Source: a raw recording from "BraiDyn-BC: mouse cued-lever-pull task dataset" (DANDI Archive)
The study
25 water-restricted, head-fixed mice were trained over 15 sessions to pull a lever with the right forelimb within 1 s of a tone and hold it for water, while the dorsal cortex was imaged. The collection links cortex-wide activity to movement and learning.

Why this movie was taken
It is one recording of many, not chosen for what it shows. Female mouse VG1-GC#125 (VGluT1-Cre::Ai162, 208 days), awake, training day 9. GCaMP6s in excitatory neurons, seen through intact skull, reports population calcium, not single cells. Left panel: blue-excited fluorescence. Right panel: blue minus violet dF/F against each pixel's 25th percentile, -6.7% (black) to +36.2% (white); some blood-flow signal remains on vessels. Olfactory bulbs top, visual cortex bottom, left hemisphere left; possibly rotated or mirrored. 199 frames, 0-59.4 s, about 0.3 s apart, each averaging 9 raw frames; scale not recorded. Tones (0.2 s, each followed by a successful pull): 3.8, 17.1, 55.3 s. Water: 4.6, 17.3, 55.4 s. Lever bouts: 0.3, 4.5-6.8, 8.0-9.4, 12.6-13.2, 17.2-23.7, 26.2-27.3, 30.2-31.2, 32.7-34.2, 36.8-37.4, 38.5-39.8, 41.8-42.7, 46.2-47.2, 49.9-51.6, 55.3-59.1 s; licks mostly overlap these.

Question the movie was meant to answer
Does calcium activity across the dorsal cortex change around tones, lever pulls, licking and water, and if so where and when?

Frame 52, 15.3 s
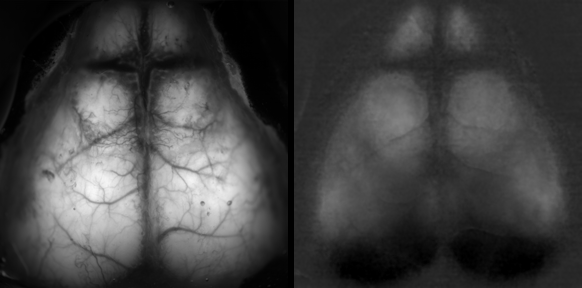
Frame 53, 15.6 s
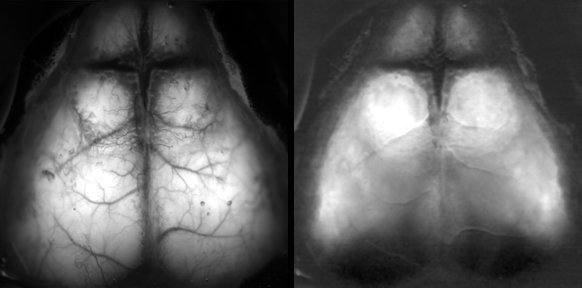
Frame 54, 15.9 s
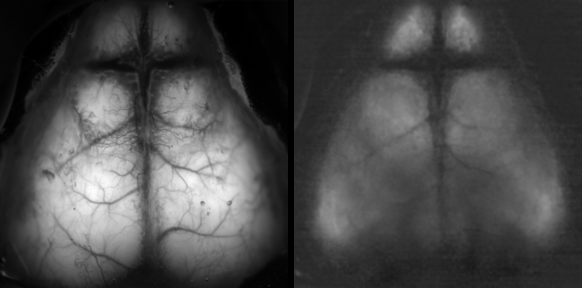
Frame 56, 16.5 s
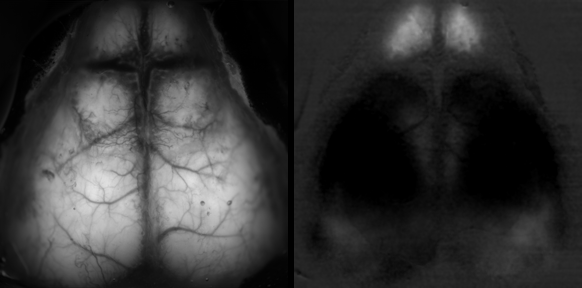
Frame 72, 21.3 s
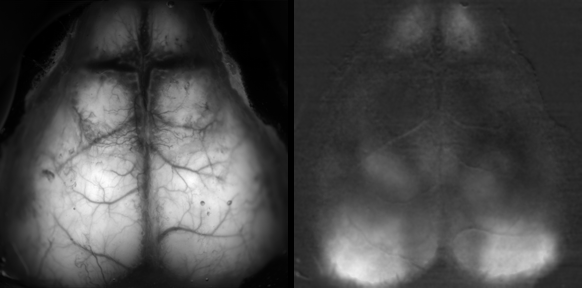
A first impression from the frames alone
Three stereotyped, near-symmetrical bursts rise and collapse within under a second, two of them with no lever movement. Seen: each burst starts from a weaker frontal-lateral or frontal rise one frame earlier, fills frontal and lateral cortex to about 25-35%, and has largely gone 0.3-0.6 s later (about 30 to 11%, 35 to 21 to 6%, 25 to 7%). Raw fluorescence rises equally. Established: GCaMP6s usually clears more slowly after strong firing, and large, brief, anterolateral, bilateral events are described as epileptiform in some GCaMP6 mouse lines (PMC5604087). Inference: a single synchronous population discharge followed by abrupt silence. Whether it is interictal-like, face- or startle-related, or arousal-related is open. If epileptiform, such events would contaminate task averages from this mouse.

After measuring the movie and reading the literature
Brief, brain-wide flashes in one trained mouse
In one mouse, the front and sides of the cortex on both sides lit up together for about half a second eight times across three one-minute films, four of them with no recorded lever pull, and film at this speed cannot tell sharp movement-related activity from a mild seizure-like discharge.

Missing tests first: no field potentials, face video, fine body-movement trace or unbinned frames were available, so no cause is shown.

Seen. 3 of 3 listed bursts are real. Frontal and lateral cortex of both hemispheres rose to 28-36 % and fell within two or three frames, with near-identical symmetrical maps. Raw fluorescence agrees, the image does not move and the surroundings stay flat. Averaging nine raw frames did not create the bursts but hides their duration: discharges of 0.05-0.3 s would all look about half a second wide. The one-minute excerpts and per-clip baselines limit rates and absence claims. The trough after the first burst is partly vascular, and a general silence is not shown.

Across this mouse's three clips I count 8 template-matching bursts: 3 here, 4 on day 12, 1 at rest before training. Mouse #78 has 2 smaller ones; mouse #63 and anaesthetised #105 have none. The claim is therefore about one mouse, with a hint in a second.

Are they separate from ordinary movement responses? My first reading, that sizes grade continuously, did not survive the check: two groups fit better than one, alone and pooled. That supports the first reader, though intermediate events exist.

Are they tied to movement? 4 of 7 task-clip bursts lie within a frame of a pull onset (chance 1.4, p 0.047). The result depends on the window (p 0.007 to 0.31), and the main clip and mouse #78 alone are at chance. 4 of 8 have no pull. Pulls without a burst evoke a slower response of about 9 %. A discharge that triggers a pull would give the same timing.

Nearest paper opened: Steinmetz et al., PMC5604087, whose interictal-like flashes are large, brief, anterolateral and bilateral. Differences: its events are more frequent, were matched to field potentials and came mostly from another line. The source paper says its animals showed no such aberrant activity (Fig. S2, not viewable). These clips contain events that superficially fit the description, but normal movement transients may have been recognised as such.

Commitment: physiological transients linked to action, face or arousal about 50 %; interictal-like about 35 %; startle or jerk about 10 %; artefact under 5 %. The flashes and their recurrence in one mouse are shown; cause, trigger and wider prevalence are untested. What is new is small: a possible further case in a line not tabulated before, in a dataset said to be free of it. The public 30 Hz frames, face keypoints and load-cell traces would be the decisive cheap check; field potentials would settle it.

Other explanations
1. Interictal-like discharge of GCaMP6 transgenics, about 35 % (raised from my first estimate because the pooled data favour two groups). For: separate prominence-width group, anterolateral, bilateral, stereotyped, half without pull, as in PMC5604087; widths fit a discharge as short as 0.05 s. Against: 3, 4 and 1 template-matching events per minute (0.02-0.07 Hz) v 0.1-0.5 Hz in its LFP data; 4 of 7 near pull onset; the authors say their animals lack such events; low incidence with Slc17a7-Cre there (1/5 Ai93, 0/7 Ai95), Ai162 not tabulated. Intermediate events (15-26 %) exist, one with the same map (day 12, 45.0 s).
2. Startle or body jerk, about 10 %. 2 s load means around the 4 pull-free bursts are low to average (0.7, 1.1, 0.3, 0.4; the 1.1 bin includes a later pull) but could hide a jerk. Short burst-linked pulls: pooled duration test p 0.11, not supported.
3. Optical, motion or blood-flow artefact, under 5 %. Raw blue agrees, no shift, outside flat. Blood flow does feed the trough.

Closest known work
PMC5604087 (opened), nearest. Same: brief, >10 % dF/F, anterolateral, bilateral flashes, no obvious behaviour, prominence-width separation. Differs: supported by LFP, 0.1-0.5 Hz, mostly Emx1/Ai93; Ai162 not tabulated. Left as new: only that similar-looking flashes occur in one VGluT1-Cre::Ai162 mouse of a set described as free of them.
PMC12307678 (opened): same mice; says such events are absent.
PMC8324299 (abstract only): widespread movement-related activity; no isolated half-second bursts in the abstract.
PMC6510533 (abstract only): bilateral fluctuations without overt behaviour, strongest near the midline, unlike here.
PMC13738511 (only the abstract available): spontaneous rotational modes predict lever pulls; not bursts.
PMC6086366 (recalled as the Ai162 paper): not in the open collection, so unchecked.

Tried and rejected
Frame splice, drift, outside light change: rejected. Sole dependence on violet subtraction: rejected. 'Burst pulls are short twitches': p 0.11. 'Sizes are a continuum when pooled': I first inferred this from the list of prominences; withdrawn, because two groups fit better (BIC 170 v 189) and the largest gap among narrow peaks is 25.9-30.8 %. Two groups remain a small-sample result, and slow pull responses help to drive it. Frontal or lateral lead: not resolvable. Brevity specific to frontolateral cortex: rejected; visual-cortex events are as brief (3.3, 48.9 s; 0.39, 0.49 s).

